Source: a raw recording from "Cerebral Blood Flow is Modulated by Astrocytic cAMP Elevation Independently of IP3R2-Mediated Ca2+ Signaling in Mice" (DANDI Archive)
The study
Astrocytes wrap the brain's blood vessels. The authors ask whether raising astrocyte cAMP changes vessel diameter, and whether this needs calcium release through IP3R2. In test mice, astrocytes express bPAC, a bacterial enzyme that makes cAMP under blue light.

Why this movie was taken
It is one of several control recordings for comparison with bPAC mice given the same 25 ms blue-light pulse. Male C57BL/6j mouse, about 10 weeks, ketamine-xylazine anaesthesia; somatosensory cortex from above, one-photon macroscope. Albumin-mScarlet labels blood plasma, so surface vessels are bright. Left: fluorescence. Right: smoothed change from the first 18 s (mid-grey none, white +5%, black -5%). Bright lines along both walls mean widening, dark lines narrowing; one bright and one dark wall means movement. The clip runs 0 to 119.2 s in 150 frames, 0.8 s apart, each averaging 4 raw frames (raw frames 231-830 of 1600). The pulse is expected at about 19 s, but its time is not stored in the file. Small sideways shifts were corrected and broad brightness changes divided out; slow, even changes in all vessels may still reflect bleaching. Scale not recorded; orientation may be rotated or mirrored.

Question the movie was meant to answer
In a control mouse, does vessel width or brightness change after the blue-light pulse, and if so, when and where?

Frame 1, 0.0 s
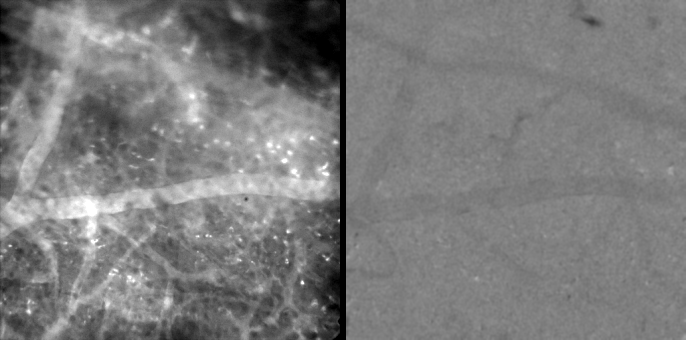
Blood plasma carrying albumin-mScarlet fills the pial vessels on the surface of the somatosensory cortex, so the signal outlines each lumen rather than its wall. One broad vessel crosses the field, joined by a second large vessel and several finer branches. Arteries and veins are not labelled; the broad trunk's calibre and tributary-like branches would suit a vein, but that is a guess. The scattered bright spots may be cells that have taken up albumin.

In other work, arteriolar smooth muscle sets vessel diameter, tuned by neurons, endothelium and astrocyte endfeet, while veins follow more passively. In bPAC mice, blue light would raise astrocyte cAMP. This control recording asks what the pulse does without that bPAC-driven rise, and whether vessels drift or fluctuate spontaneously under ketamine-xylazine.

The pulse is still about 19 s away, so this is resting tone. The vessels sit close to their baseline mean, though the trunk, an arching vessel above it and a thin branch between them are slightly dimmer than their 18 s average. A faint dark line follows mainly one wall of the trunk, which fits a slight displacement or small width difference better than clear two-sided constriction. The preparation is therefore near steady, but not perfectly still, before any stimulus.

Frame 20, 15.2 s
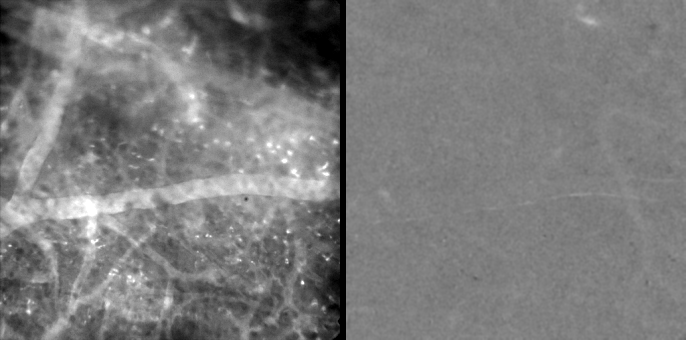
The pial vessels stay close to resting calibre, and the pulse is still about 4 s away. The trunk's width wavers by only about 0.5% around its mean. Its lumen signal climbs steadily from 0.0 s, by roughly 0.3%, so its early dimness belongs to a slow rise rather than a constriction that ended. Plasma renewed by flow, against tissue label that bleaches, could produce this.

The smaller vessels already fluctuate without any stimulus. The arch and a vessel running straight on from it, past the second large vessel, brighten slightly at 1.6-4.0 s, dim at about 4.8-8.0 s and then recover. A thin branch running from the arch toward the trunk is dark at 0.0 s and bright at 10.4-11.2 s. Vasomotion could do this, and so could a changing share of red cells in the blood passing through.

The trunk's two walls change in opposite senses. At 2.4-3.2 s the wall facing the arch is bright and the other dark, at 6.4 s this reverses, and at 15.2 s the far wall is bright while its partner is slightly dark. This fits residual brain motion, perhaps from breathing or pulse, rather than sustained dilation. These reversals set the baseline noise for judging any later response.

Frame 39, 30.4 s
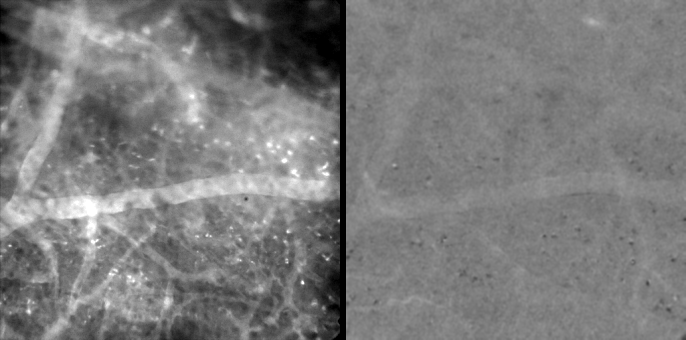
Several thin pial branches gain and lose plasma signal around the expected pulse. The branch crossing the far end of the trunk starts first. It brightens from about 13 s, is plain by 16.0-18.4 s, peaks near 20.0 s, fades by 22.4 s and returns from 25.6 s, so its filling began before the light. The vessel beside the second large vessel steps up at 19.2-20.0 s. The arch and its straight continuation peak at 21.6 s, drop by 24.0 s and peak again at 27.2 s. A fine oblique branch between arch and trunk shows briefly at 25.6 s.

This mouse lacks the bPAC-driven cAMP rise, so that cannot be the cause. Branches out of step fit spontaneous vasomotion, which in anaesthetised mice is strong in cerebral arterioles but not venules (PMC10942987). A changing mix of plasma and red cells would look similar, because no paired bright walls show these lumens widening. In naive mice, trains of blue light relaxed arteriolar muscle above about 0.4-0.8 mJ (PMC5290324). The dose here is not given, so light may still have contributed to the branches that rose at 19-22 s.

The trunk's lumen keeps rising at the rate it had before the pulse, about 1.2% per minute, with unchanged width. Slow signal drift is therefore likelier than venous widening.

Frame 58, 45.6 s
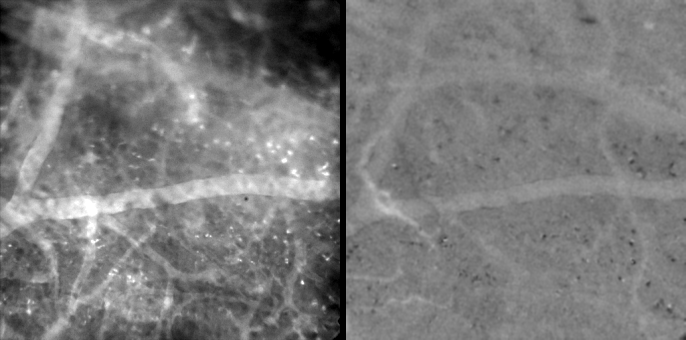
Two thin limbs of one vascular loop now change in opposite directions, which looks like blood being redistributed between them. The outer limb follows the outer side of the second large vessel and crosses the trunk. It is barely raised at 32.8 s, bright by 35.2 s and still bright at 45.6 s. The inner limb leaves the same fork, runs through the tissue between the second large vessel and the arch, crosses the trunk separately and meets the outer limb just beyond it. It darkens from 35.2 s, is darkest at 37.6-40.0 s and remains faintly dark at 45.6 s.

Their widely separated courses rule out one displaced vessel or wall. One limb may have narrowed while the other opened. Alternatively, red cells diverted into the inner limb would leave the outer one richer in labelled plasma, since red cells and plasma divide unequally at small-vessel bifurcations (PMC6750893). Starting about 16 s after the expected pulse, this is late for a direct light effect, though a delayed response remains possible.

The arch flickers separately, with peaks near 37.6, 41.6 and 44.8 s that are strongest inside its lumen rather than at its walls. The trunk's lumen brightens further, but its width stays within 1% of baseline, so the vein has not dilated.

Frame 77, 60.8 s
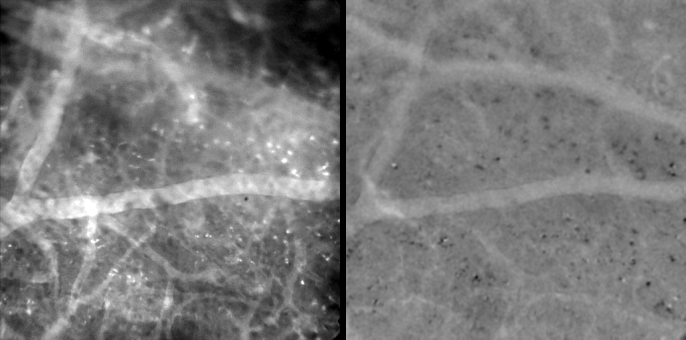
The loop's two limbs drift back toward balance, while the other small vessels keep filling at their own times. The inner limb is still dark at 48.0 s and near neutral by 53.6 s. The outer limb stays bright to about 51 s, is weak by 55.2 s and is faintly raised again at 60.8 s. Their opposite, reversible changes suggest a shared supply being divided differently, by changing tone or by red cells favouring one limb, rather than tissue displacement.

The branch over the trunk's far end peaks at 48.0 s and has almost gone by 52.8-54.4 s. As it fades, the arch and its straight continuation recover from a dip at 46.4-47.2 s and are strong from 53.6 to 58.4 s, about 35-40 s after the expected pulse. Their changing signal occupies only part of the arch's width. Either a narrow active vessel overlies a broader one, or a stream of plasma-rich blood runs along one side of a shared lumen. Such streams form where vessels join, as in veins, so I cannot safely call the arch an arteriole.

Both large vessels keep a raised lumen signal without paired bright walls, and the trunk's width remains within 1% of baseline. This favours slow signal drift over venous widening.

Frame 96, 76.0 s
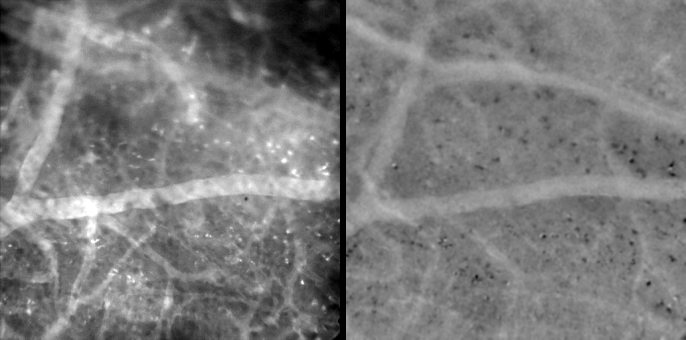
The small vessels go through another round of filling, about 50 s after the expected pulse, with no fixed order between them. The outer limb beside the second large vessel rises gradually from about 60 s, peaks at 70.4 s and fades by 76.0 s. The arch and its straight continuation are lowest at 63.2 s and have already risen by 67.2 s, before that peak, with a second maximum at 72.0-72.8 s. Independent timing fits spontaneous activity better than one response to light, but it does not say whether smooth muscle or red-cell traffic drives it.

Where the outer limb crosses the trunk, its signal includes a small ring that has kept the same place since 35.2 s. This is better read as a tiny side loop than as both walls of a widening vessel. A short dark line between the outer limb and the edge of the second large vessel at 63-69 s is also distinct from the inner limb, which is near neutral at 63.2 s and slightly dark at 68.0-70.4 s.

The trunk's lumen is now about 1% above baseline without widening, while scattered spots have darkened by about 0.4%. Static label may be bleaching while flow renews plasma, so correcting the overall fading could make unchanged veins look brighter.

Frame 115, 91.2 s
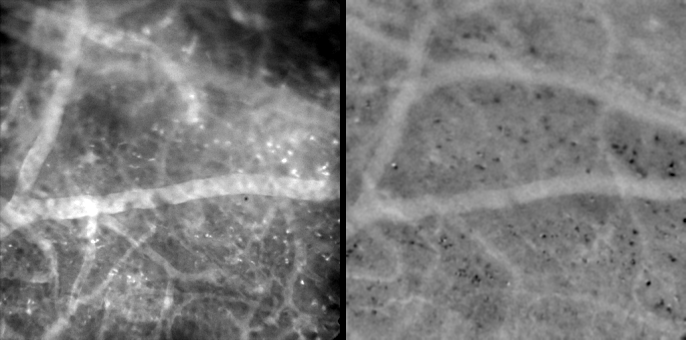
The small vessels keep filling and emptying out of step, now about 60-70 s after the expected pulse, as spontaneous local fluctuation would predict. The arch and its straight continuation stay high from 78.4 to 80.8 s, fall to a trough at 85.6 s and recover by 89.6 s. The outer limb beside the second large vessel is weak at 78.4 s, bright by 80.8-81.6 s, bright again at 88.8 s and fading by 91.2 s. The branch over the trunk's far end strengthens at 78.4 s and again around 88.8-90.4 s, while a thin branch beyond the arch is clearest near 88 s.

During the trough, a broader and steadier arch remains, curving toward the second large vessel. A narrow active vessel crossing a venous tributary would explain this. So would two streams side by side in one vein, with only the stream arriving from the straight continuation changing its plasma content. Because the signal rises in the lumen without bright walls, the second reading needs no change in smooth-muscle tone.

The large lumens stay raised without paired bright walls, and the trunk keeps its baseline width to within 1%, so there is still no sign of venous widening.

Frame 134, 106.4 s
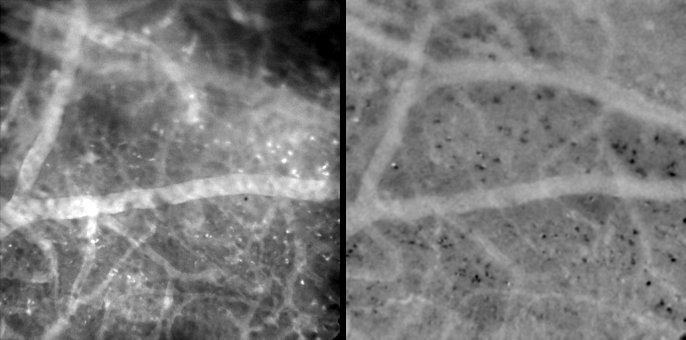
The two limbs of the loop change roles between about 72 and 87 s after the expected pulse, so plasma and red cells are still being redistributed. At 96.8 s the outer limb flares along its whole course for about a second, while the inner limb dips at that moment. The outer limb then fades, and by 102.4-106.4 s the inner limb is the brighter of the two, above its own baseline. The reciprocal flare again suggests that what one limb gains, the other loses.

The branch over the trunk's far end peaks at about 99-100 s, weakens by 103.2 s and returns at 106.4 s. The fine oblique branch between the arch and the trunk is faint at 91-96 s, fills by 99-100 s and remains visible to 106.4 s. The thin branch beyond the arch is clearest earlier, at 92.0 and 97.6 s, and is weak again by 100-102 s. The two meet the arch close together, but their different timing gives no evidence that they are one vessel. Separate branches may be adjusting tone, or receiving blood with a different share of red cells.

The large lumens remain raised without paired bright walls, and the trunk's width is unchanged, so venous widening is still unsupported.

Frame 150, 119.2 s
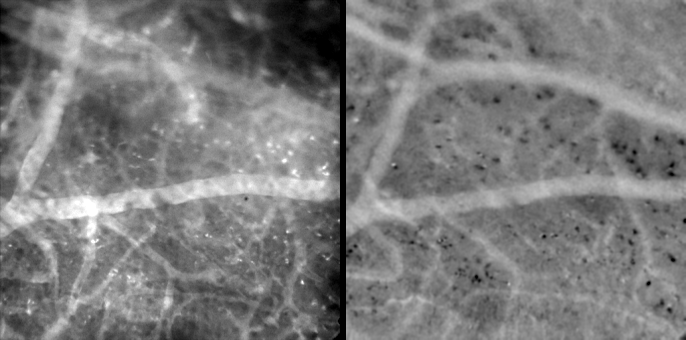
The loop's limbs swap once more, about 90-100 s after the expected pulse, so the recording ends without a common resting state. The inner limb, dark at 36-48 s, is brightest at 111.2-114.4 s and visible as a bright line across the trunk. The outer limb is then at its dimmest. By 116.8-119.2 s the inner limb has faded and the outer one has brightened near the trunk. Such exchange between neighbours argues against a focus shift or a general pressure change. It fits flow or red cells being shared differently between two paths, with or without local changes in tone.

The arch and its straight continuation peak at 110.4 and 113.6 s, fall by 116.0-117.6 s and return at 119.2 s. The fine oblique branch stays filled, clearest near 112.0 and 116.8 s. The thin branch beyond the arch is bright at 111.2 and 116.0 s but weak at 112.0-113.6 s and after 118 s. These branches show no steady common timing, and none is simply opposite to the arch.

Overall, this control shows fluctuating small vessels and a slow lumen rise in large ones. The trunk ends within 1% of its starting width, with no sustained two-walled widening tied to the pulse. A brief light effect at about 19-22 s remains possible.

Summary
Albumin-labelled plasma outlines the lumens of the pial vessels. In other work, smooth muscle sets arteriolar diameter, and vasomotion is strong in arterioles but not venules (PMC10942987). Small vessels here fluctuate throughout, including before the expected pulse at about 19 s: the arch dims at 4.8-8.0 s, and the far-end branch begins filling at about 13 s. The vessel beside the second large vessel rises at 19.2-20.0 s and the arch peaks at 21.6 s, both briefly. From 35.2 s the outer limb of a small loop brightens while its inner limb darkens, clearest at 37.6-40.0 s. The balance reverses at 111.2-114.4 s and swings back by 119.2 s. Changes in arteriolar tone or in the sharing of red cells between branches could explain this, and the movie does not decide between them. The trunk, probably a vein, gains about 1.6% lumen signal at a fairly steady rate from 0.0 s, with its width unchanged to within 1%. Scattered spots darken over the same time, so uneven bleaching may explain much of that rise.

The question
Partly answered. The large vessels show no widening after the pulse. The trunk's width stays within 1%, and its lumen brightens at the same rate before and just after the pulse, about 1.2% per minute, so the rise is not a response to it. Other control recordings from this study show similar slow rises and darkening spots. The finer vessels do change brightness, at 19.2-22.4 s in the vessel beside the second large vessel and the arch, and more strongly from 35.2 s in the loop. Activity before the pulse, recurrence to the end and opposite changes in neighbouring limbs argue against one light response. No vessel shows convincing bright lines along both walls. With no stored pulse time, an unknown light dose and a short baseline, a small effect at 19-22 s cannot be excluded.

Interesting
1. Two limbs of one loop vary in antiphase (clearest at 35.2-48.0 s, 96.8 s and 111.2-119.2 s; correlation about -0.7). One may narrow as the other opens, or red cells may switch between them. The antiphase is clear; the cause is open. Line-scan two-photon imaging of diameter and red-cell flux in both limbs would separate these.

2. The fast signal from the arch's straight continuation occupies only part of the arch's width, while other lanes vary differently. This could be unmixed streams below a venous junction, or a thin vessel crossing a broader one. Moderate confidence in the lanes, low in their cause. Volumetric imaging with flow direction would test it.

3. Scattered bright spots darkened progressively, by about 0.6%, while large lumens brightened. The spots may be perivascular macrophages, or clumped label, since aggregates of a related albumin tag have been seen at the brain surface (PMC12698288). The darkening is clear; identity is a guess. CD206 staining would identify macrophages, and varying excitation dose or inserting dark intervals would test bleaching.

